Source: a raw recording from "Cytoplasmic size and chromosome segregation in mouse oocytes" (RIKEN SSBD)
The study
The authors artificially decrease or enlarge the cytoplasm of mouse oocytes, film controls alongside, and ask whether cytoplasmic size affects the acentrosomal spindle and chromosome segregation in meiosis I.

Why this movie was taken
It is one of many live recordings made to compare meiosis I between oocytes of different cytoplasmic size. Whether this oocyte was halved, doubled or a control was not recorded, nor was its stage at the first frame. Left panel: confocal fluorescence, a maximum projection of 11 planes 4 µm apart; green (EGFP) is probably spindle microtubules and magenta (mCherry) probably chromosomes, both inferred because the archive names no markers. Right panel: transmitted light, middle plane only. The field is 53 µm (0.119 µm per pixel). There are 162 frames about 5.17 min apart, from 0 to 831.9 min; 39 are missing and black. Jumps of the whole field are probably re-centring by the microscope. Images are smoothed, with gamma 0.8 and one fixed contrast per channel, so a weak channel may show mostly background; bleaching is uncorrected. The movie was not chosen for what it shows and may be uneventful.

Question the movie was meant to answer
How do the green and magenta signals change in shape, position and arrangement in this oocyte over time, and does any chromosome segregation occur while it is filmed?

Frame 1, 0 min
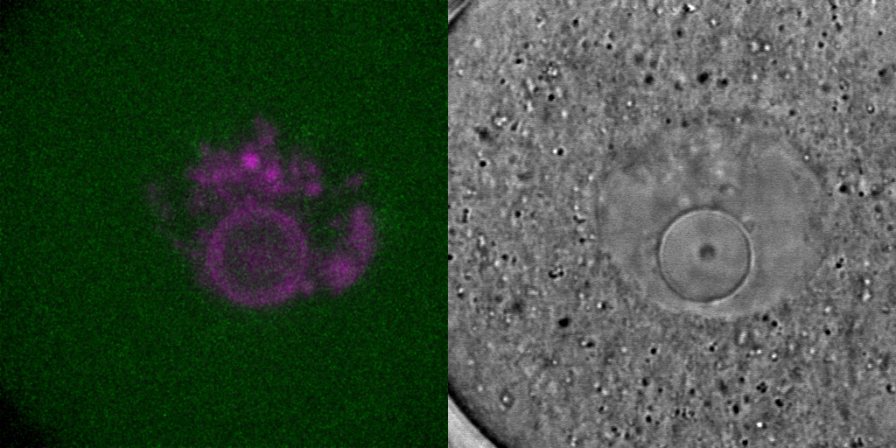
This oocyte is still in prophase I: its nucleus, the germinal vesicle, is intact, a smooth area about 26 µm wide in granular cytoplasm, holding a round nucleolus of about 11 µm. The probable chromosome marker rings the nucleolus and forms clumps elsewhere in the nucleus, so the homologous chromosomes, presumably still paired as bivalents, are not yet individually condensed. A chromatin-ringed nucleolus is, in other work, typical of fully grown oocytes competent to resume meiosis. The probable microtubule marker is diffuse, with no spindle or distinct aster. Only part of the cell fits in the field, with its edge just visible, so its size cannot be judged.

In mouse oocytes generally, high cAMP holds CDK1 inactive. When that brake lifts, the nuclear envelope breaks down and chromosomes condense. Lacking centrioles, the oocyte builds its spindle from many microtubule-organizing centres and from microtubules nucleated around chromosomes, then sorts these into two poles over hours. Once kinetochores are attached and the checkpoint is satisfied, APC/C activates separase, homologs part, and one set enters a small polar body.

The experiment asks whether cytoplasmic volume changes this process, perhaps by diluting or limiting factors that shape the spindle and the checkpoint signal. Meiotic resumption is not yet visible here.

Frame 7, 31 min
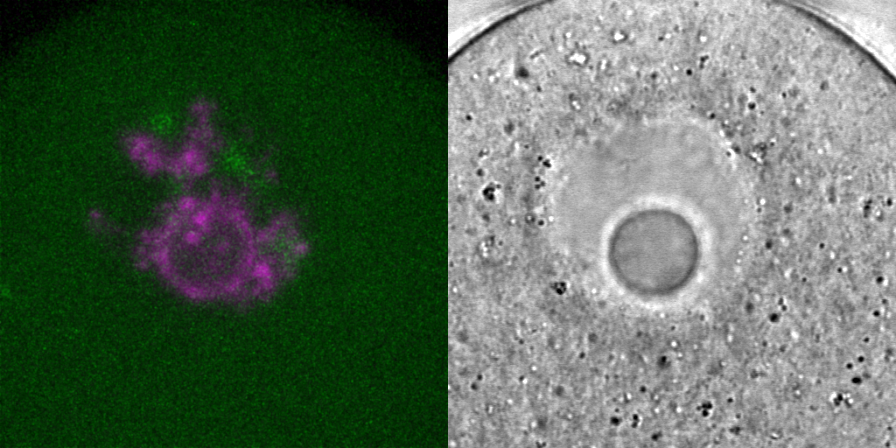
The oocyte is moving out of its prophase arrest: the chromosomes are condensing, and microtubules have probably started to assemble at the nucleus. The chromosome marker now forms tighter clumps, one group set apart and others crowding the nucleolus, although individual bivalents cannot be told apart. The microtubule marker, almost uniform at 5 min, shows three weak patches by 31 min: a small ring and a patch beside the detached clump, and another beside the nucleolus. These are probably early microtubules around organizing centres that gather at the nuclear envelope; the projection cannot show whether they lie on or inside the nucleus.

CDK1 activity rising would explain both changes. Envelope breakdown may be starting, since the fine nuclear outline seen at 5 min has become a blurred border and the smooth region is slightly narrower, about 24 µm. A focus shift could also blur it, however, and the nucleolus remains round and granules still stay out of the nuclear area. No bipolar spindle has formed yet.

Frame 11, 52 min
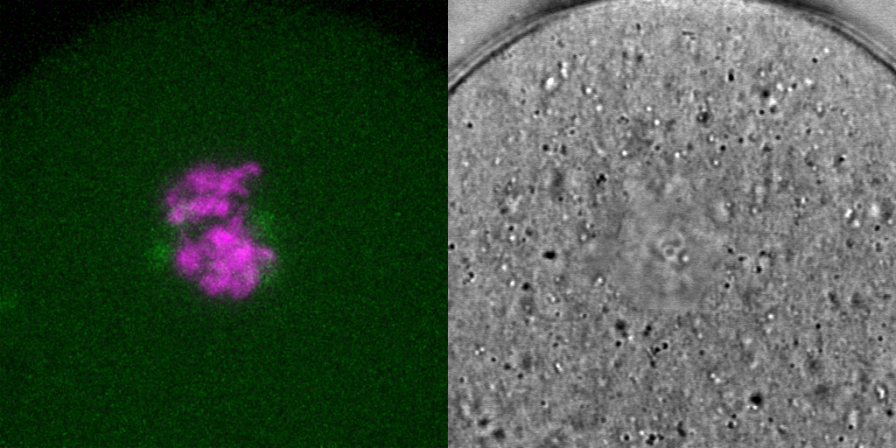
The nuclear envelope has broken down, so the oocyte has resumed meiosis I. Between 31 and 41 min the nuclear border disappears and the nucleolus shrinks from about 11 µm to a ring of about 3 µm, leaving only tiny remnants by 52 min. Losing both within about 10 min argues against a focus shift and supports the earlier suspicion that breakdown was near. High CDK1 activity, which disassembles lamina and nucleolus in other cells, probably drives it. A patch poor in granules still marks the former nucleus.

The chromosomes draw together from about 25 µm across to two touching masses roughly 16 by 13 µm. At 41 min one mass still encircles the nucleolar remnant, so that chromatin probably closed in as its support dissolved. The brighter chromosome marker fits compaction, though marker accumulation could contribute. Weak microtubule patches now flank the masses, probably organizing centres with short microtubules. The two masses are not segregated homologs: no bipolar spindle has formed.

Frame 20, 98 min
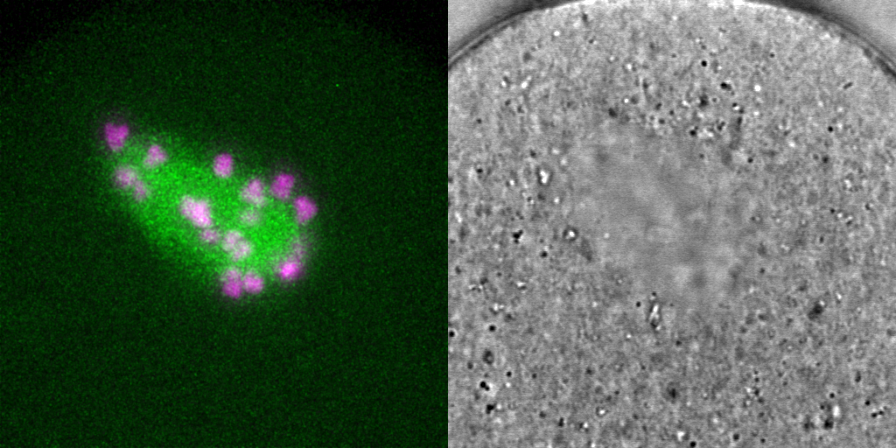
The oocyte is building its acentrosomal spindle, and its chromosomes have separated from one another into individual bodies. Microtubules thicken first on one side of the chromosome mass at 62 min, form a loose ball about 20 µm across by 72 min, then stretch by 93-98 min into a body roughly 26 by 14 µm, tapered at one end and blunt at the other. Organizing centres and chromosome-driven nucleation (Ran-GTP) probably both contribute, with motors such as kinesin-5 starting to sort the microtubules. The granule-poor zone elongates with it, as the spindle excludes organelles.

As microtubules grow, the clumped chromatin resolves into about 15 compact bodies, many at the edge of the microtubule mass, probably bivalents with some overlapping among the expected 20. Growing microtubules may push them outward; in other mouse oocytes, bivalents spread over the early spindle's surface before congressing. Chromosomes scattered to both ends are not segregated homologs: there is no metaphase plate, and the elongated shape does not yet prove two organized poles.

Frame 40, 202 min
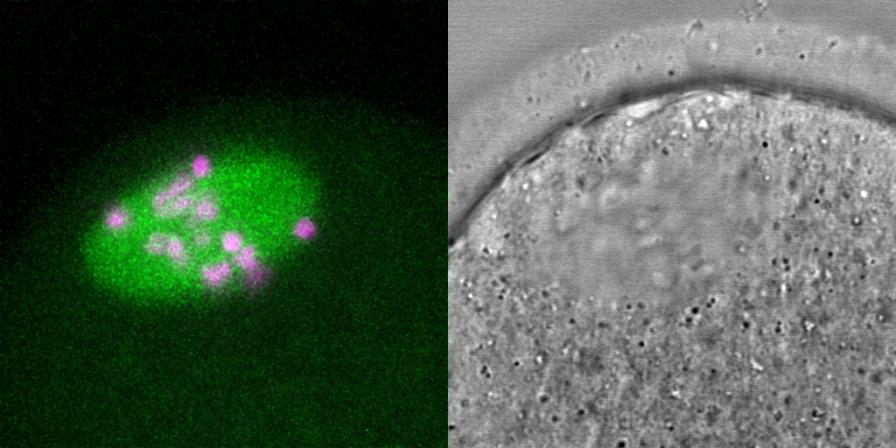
The oocyte moves its spindle from the cell interior toward the cortex while bringing most chromosomes to the spindle's middle, late in prometaphase I. The spindle lengthens from about 26 to 34 µm by 140-150 min and its tapered end broadens, probably as kinesin-5 slides antiparallel microtubules apart. It then shortens to about 28 µm by 171-202 min and widens slightly; its axis swings by about 40° over the same time, so tilt may account for part of this. Meanwhile its centre comes from about 25 µm to about 13 µm from the nearest cell edge, side-on rather than pole first. In mouse oocytes generally, the first movement away from the cell centre depends on actin nucleated by formin-2 (PMC6959240), the likely driver here. Whole-cell rolling is less likely, since the cell's section in the plane is no wider at the end than at the start.

Chromosomes stay scattered along the spindle until at least 165 min. By 202 min most occupy an irregular band across it, leaving microtubule-rich regions toward both ends, the best evidence yet for two poles. Chromosome-arm motors and kinetochore attachments probably drive this gathering, which a new viewing angle could exaggerate. One chromosome remains near each end, probably lacking stable attachment to both poles; such chromosomes can sustain checkpoint signalling. They are not separated homologs.

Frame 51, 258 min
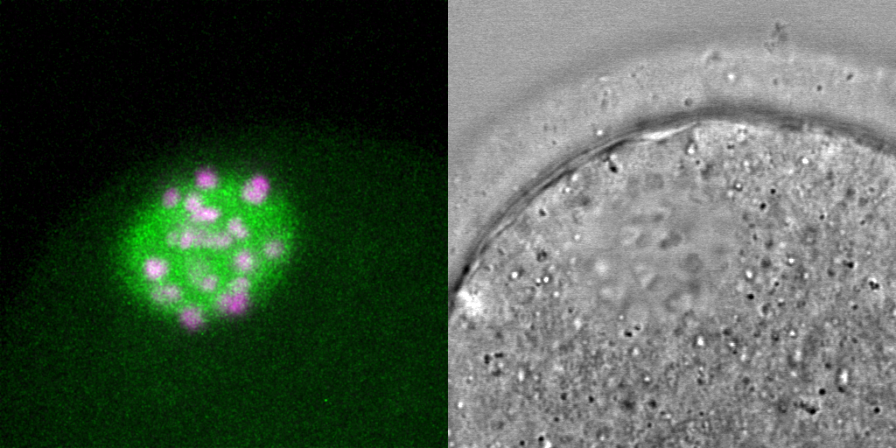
The oocyte finishes gathering its outlying chromosomes toward the spindle's middle, then its spindle probably turns so that we look at it more obliquely. The chromosome near each end at 202 min is no longer isolated there by 212 min, and by 227 min most bivalents form a band about 18 µm long across a roughly 27 µm spindle, with one or two still off it. Since the band persists and tightens, viewing angle alone does not explain the earlier gathering; bipolar attachment is probably advancing.

By 248-258 min the microtubule outline shortens to an oval about 22 by 17 µm, no wider than before, and the chromosomes spread over about 20 by 16 µm, nearly as wide as the band was long. That fits a plate tilted well toward us but not fully face-on, and the granule-poor zone also rounds. The projection hides depth, so spindle shortening with chromosome scattering remains possible. Actin-driven spindle movement or rolling of the whole oocyte could cause the turn. No segregation is evident.

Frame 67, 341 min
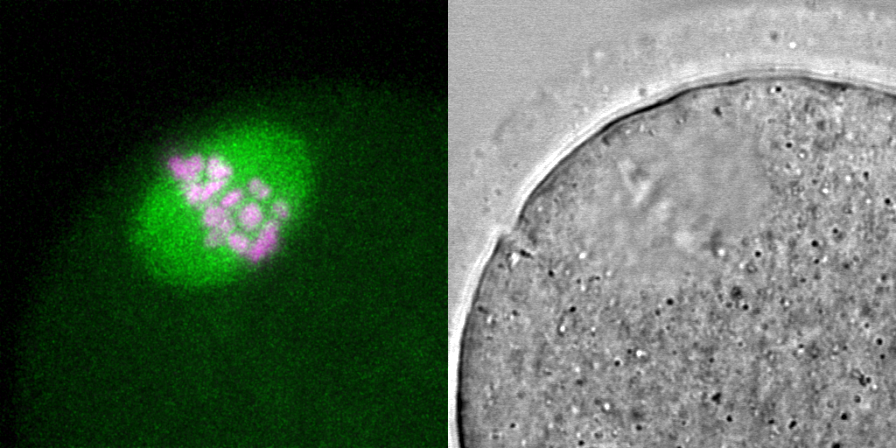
The spindle turns back toward a side view and the bivalents reappear as a plate between two microtubule-rich halves, so the oocyte is nearing or entering metaphase I. From the shortened outline at 258 min, microtubules extend past the chromosomes by 300 min. At 315 min the chromosomes fill an oval about 12 by 17 µm, and by 341 min a band about 17 µm long, with most bivalents within 5-8 µm, crosses a blunt spindle about 24 µm long. This gradual return, at nearly the earlier plate length, supports rotation over collapse and reassembly, although further congression may also have narrowed the band.

One end of the plate stays broader, with a few bivalents off line, from residual tilt or incomplete alignment. The spindle stays beneath the cortex and roughly parallel to it, its near side a few micrometres away. Its centre comes only about a micrometre closer over this interval, from about 12 to 11 µm, so the earlier relocation has largely levelled off. Homologs have not separated about 5 h after envelope breakdown; the checkpoint probably still restrains APC/C.

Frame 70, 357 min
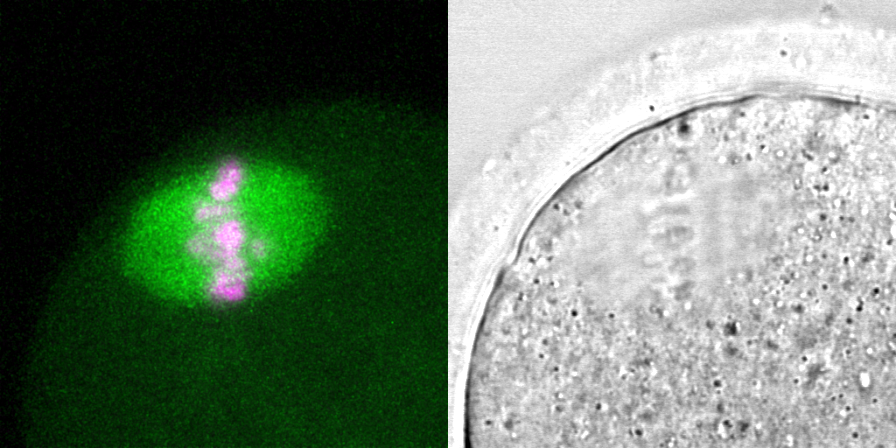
Most of the oocyte's bivalents now line up across the spindle's equator in a metaphase I plate seen nearly edge-on, although a few still lie off it. At 346 min they fill a broad band of separate bodies; by 357 min the main row is about 4 µm wide and 17 µm long, crossing a spindle about 25 by 17 µm. Length and spindle size barely change, so much of the narrowing is probably a more exact side view, with some real alignment. Transmitted light shows a matching row of short bars parallel to the spindle axis, as expected if homologous kinetochores are pulled toward opposite poles.

The fainter bodies off the plate on both sides are probably bivalents not fully aligned.

Between 341 and 357 min the row of chromosomes turns by about 45°, the microtubule outline by only about 20°, while a notch at the oocyte's edge keeps its place. The spindle therefore probably turns inside the cell, perhaps through actin forces, with tilt adding to the apparent swing of the plate, unless the notch belongs to the zona and the oocyte rolls within it. Homologs remain together.

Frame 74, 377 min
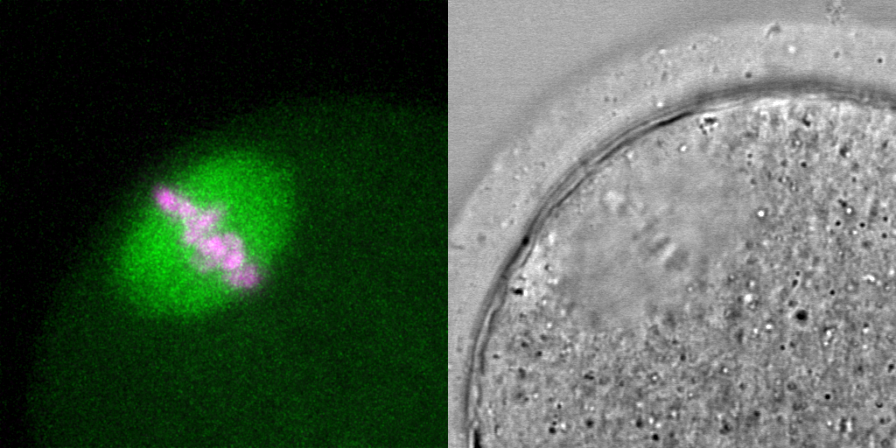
The oocyte is still aligning its bivalents, and its spindle swings until it lies more nearly parallel to the nearby cortex. By 362-367 min the plate widens and becomes irregular: one arm of chromosomes reaches about 5 µm toward a pole, while another body stays off the opposite side. By 377 min nearly all fit a compact, slightly ragged row about 16 µm long. Tilt may exaggerate both the spreading and the tightening. Some bivalents were probably still shifting as kinetochores lost and regained microtubules; in mouse oocytes generally, Aurora kinases destabilize faulty attachments.

The plate swings back by about 40° and the microtubule outline by about 25°, while the spindle remains roughly 25 µm long, so the structure turns largely intact, back and forth within half an hour. One plate end now projects toward the cortex, a few micrometres away. Actin forces or rolling could cause this. Homologs remain together, and neither spindle pole has clearly moved to the surface.

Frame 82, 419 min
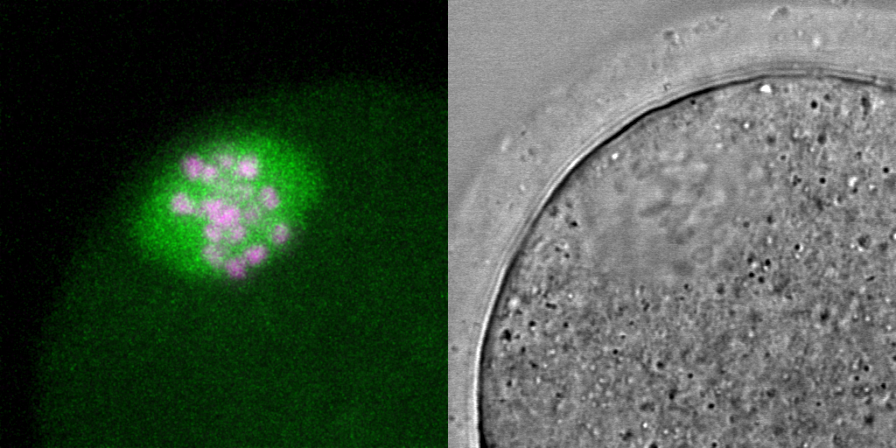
The oocyte has not begun anaphase: its bivalents open out from the compact row and scatter over much of the spindle, probably through renewed tilting plus genuinely unfinished alignment. The row broadens from 382 min into separate bodies by 393-398 min, narrows again at 403 min, then by 419 min covers an area roughly 15 µm across, close to the earlier plate length. Several bodies now lie near its rim, as expected for a plate seen obliquely. The spindle still looks oval, about 22 by 17 µm, so the view is not fully down its axis, and tilt may not explain all the spreading.

One body sits a few micrometres toward the same pole from 393 min on, even in the narrower view at 403 min, and is probably a bivalent with unstable attachments. The spindle neither elongates nor carries two parting chromosome sets, so homologs appear to remain joined about 6 h after envelope breakdown. It stays beneath the cortex without clear further migration.

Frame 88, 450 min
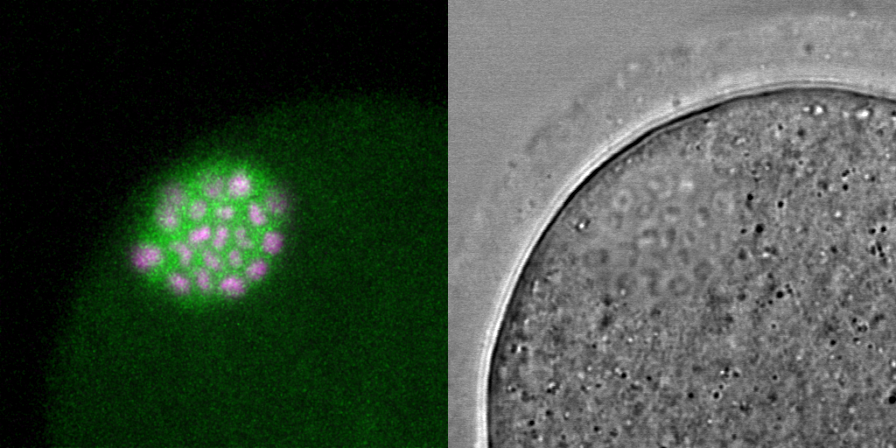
The spindle turns until we look almost straight along its axis, exposing a metaphase I plate whose bivalents are spread side by side across the equator. From 424 to 444 min the spindle stays oval and the bivalents partly overlap. By 450 min it appears as a disc about 18-19 µm wide, and roughly 20 separate bodies can be counted, matching the mouse's 20 bivalents. Many appear together as small rings in the single transmitted-light plane, which supports one flat layer rather than two parting sets. Homologs therefore probably remain joined, nearly 7 h after envelope breakdown.

Microtubules fill the gaps between bivalents, probably including kinetochore fibres and pole-to-pole bundles that help keep them apart. This view suggests that tilt explained more of the spreading at 419 min than I allowed. One bivalent protrudes at the disc's rim, but the view hides any displacement toward a pole. The turn, most obvious in the last 5 min, may reflect actin forces or oocyte rolling.

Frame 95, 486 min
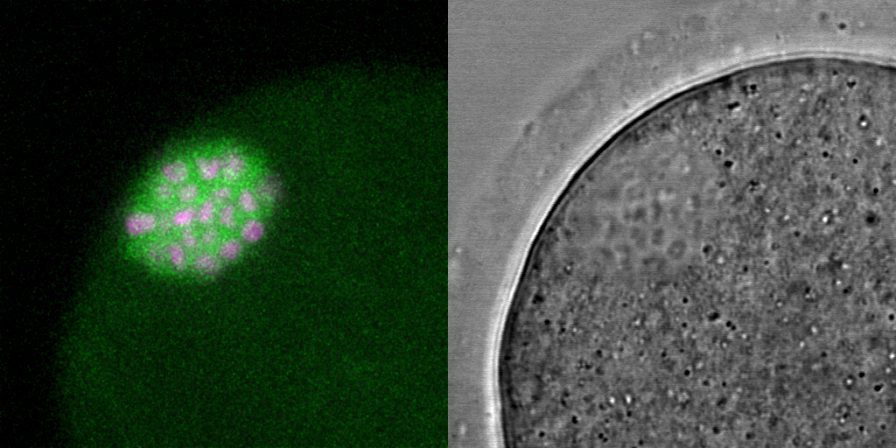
The oocyte holds its metaphase I plate, with bivalents keeping nearly the same neighbours for about 35 min. We still look close to the spindle's axis. A bivalent stays protruding from the rim nearest the cortex, and a bright one or close pair stays near the centre, so kinetochore fibres and surrounding microtubule bundles are probably holding each chromosome in place. At 465 min the bivalents along the rim facing the cell interior dim, then brighten by 475 min. That passing change fits slight tilting better than chromosomes leaving the plate.

The disc stays about 18 µm wide, and many bivalents still share the transmitted-light plane, so anaphase is not evident about 7.5 h after envelope breakdown. Homologs parting along this axis would overlap in the projection, however, so early separation could be missed. The checkpoint probably still limits APC/C. The spindle remains just beneath the cortex, perhaps a micrometre or two nearer at 486 min, too little to establish migration.

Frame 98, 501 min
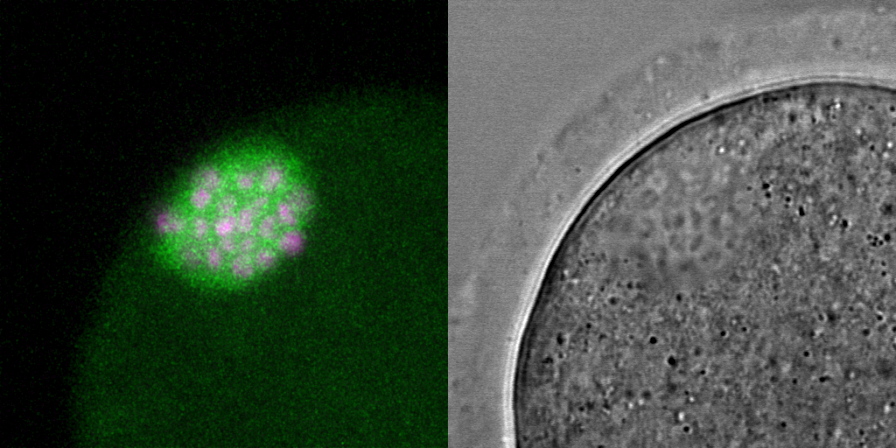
The oocyte still holds its bivalents together in metaphase I while its spindle rocks briefly and its chromosomes then return to their former layout. At 491 min the microtubule outline lengthens slightly to about 21 by 15 µm, roughly parallel to the cortex, microtubules show beyond the chromosomes at both ends, and the spread of chromosomes narrows. By 501 min about 20 bodies are spread out again in nearly their former arrangement, although the outline stays slightly oval, about 20 by 15 µm. Rigid rocking, from actin forces or oocyte movement, explains this better than chromosomes leaving and rejoining the plate.

The tilt helps with the earlier concern that separation along the viewing axis could be hidden: the oblique view shows one spread of chromosomes rather than two parting sets, although a small separation could still escape.

One body on the interior-facing rim stays at the edge of the microtubule mass throughout, and another protrudes again near the cortex. They are probably peripheral bivalents, but their attachments cannot be judged. About 7.7 h after envelope breakdown, anaphase has not visibly begun.

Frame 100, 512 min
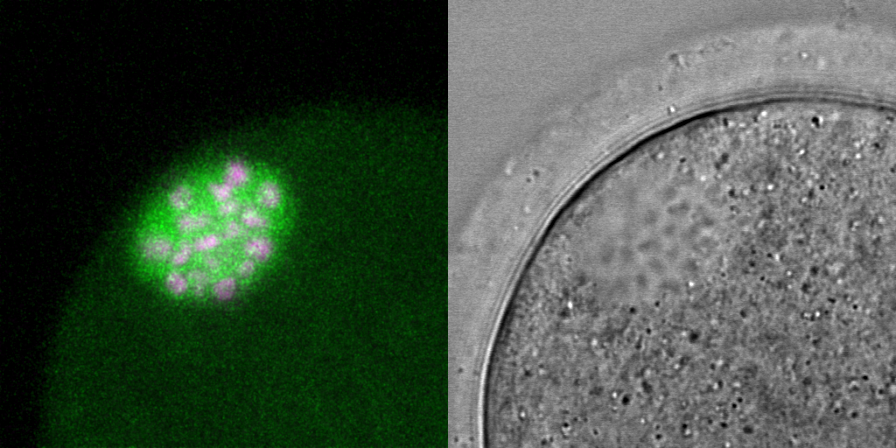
The oocyte stays in metaphase I while its spindle rocks in depth and makes only a small turn, roughly 10°, around its own pole-to-pole axis. Between 501 and 506 min the bivalents keep nearly the same places and neighbours around the bright central body or close pair. What changes is which rim bivalents stand out: the one near the cortex and the one on the interior-facing rim become less prominent, while others elsewhere on the rim brighten. That fits a plate tilting, so that some bivalents leave focus as others enter it, better than bivalents travelling around the rim. The small shared turn follows between 506 and 512 min.

The spindle stays beside the same stretch of cortex, so weak forces acting on the spindle inside the cell, perhaps from actin or cytoplasmic flow, are a sufficient explanation.

The former cortical outlier is faint at 512 min and overlaps the microtubules, again as expected from a slight tilt. Most bivalents still share the transmitted-light plane and the microtubule outline remains about 20 by 15 µm, so segregation is not evident, though separation along the axis would be partly hidden.

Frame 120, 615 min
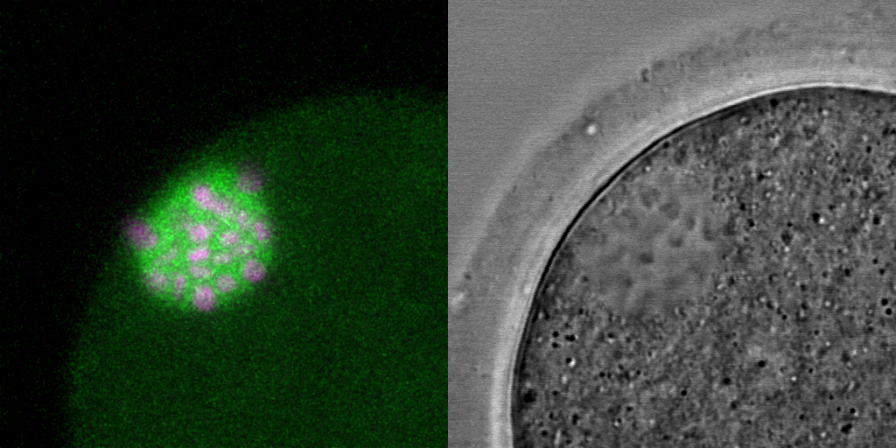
The oocyte still holds one spread metaphase I plate, but two peripheral bivalents now sit at or just outside the microtubule disc. One strongly marked bivalent, or close pair, stands out at the rim nearest the cortex from about 543-553 min. By 615 min it lies almost against the cortex, mostly beyond the microtubules, and a second, dimmer body protrudes elsewhere on the rim. The disc is slightly smaller, averaging about 16-17 µm, so fewer or more tightly gathered microtubules may be leaving these bivalents exposed, although tilt could contribute. Their attachments remain unknown.

Between 568 and 574 min the bivalents turn together by about 18° around the spindle's axis, while the spindle stays beside the same cortex; it therefore turns inside the cell, perhaps through actin-dependent forces or cytoplasmic flow. The bright central body and several neighbours keep their arrangement from 579 to 615 min, arguing against wholesale rearrangement. Fewer bivalents are sharp in transmitted light at 615 min, probably because the plate tilted or left that plane; early separation along the viewing axis remains possible.

About 9.5 h after envelope breakdown, there is no visible anaphase or polar body in this part of the oocyte. Persistent checkpoint signalling could explain the delay, but gaps between recorded frames hide intermediate movements.

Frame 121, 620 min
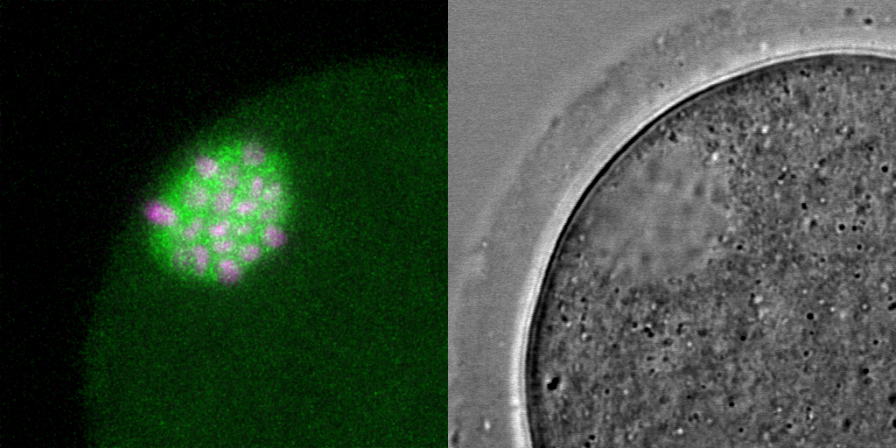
The oocyte remains in metaphase I while its spindle makes another small turn, roughly 10°, around its pole-to-pole axis. After allowing for the shift of the field, the bivalents move around the disc in the same direction and largely keep their neighbours. Shared rotation, perhaps with slight tilting, therefore explains their movement better than individual migration; actin forces or cytoplasmic flow could drive it.

The cortical bivalent or close pair persists and brightens into a body about 4 µm long, its outer end free of detectable microtubules and its inner end overlapping the spindle. It has probably come better into focus, so the brightening need not mean more condensation. The dim rim body that protruded at 615 min now lies over microtubules and the disc is about 17 µm wide, so tilt probably exaggerated both the earlier exposure and the apparent shrinkage.

About 19-20 bodies can be counted, as expected for joined bivalents, but homologs parting along the viewing axis could still overlap. No polar body is visible.

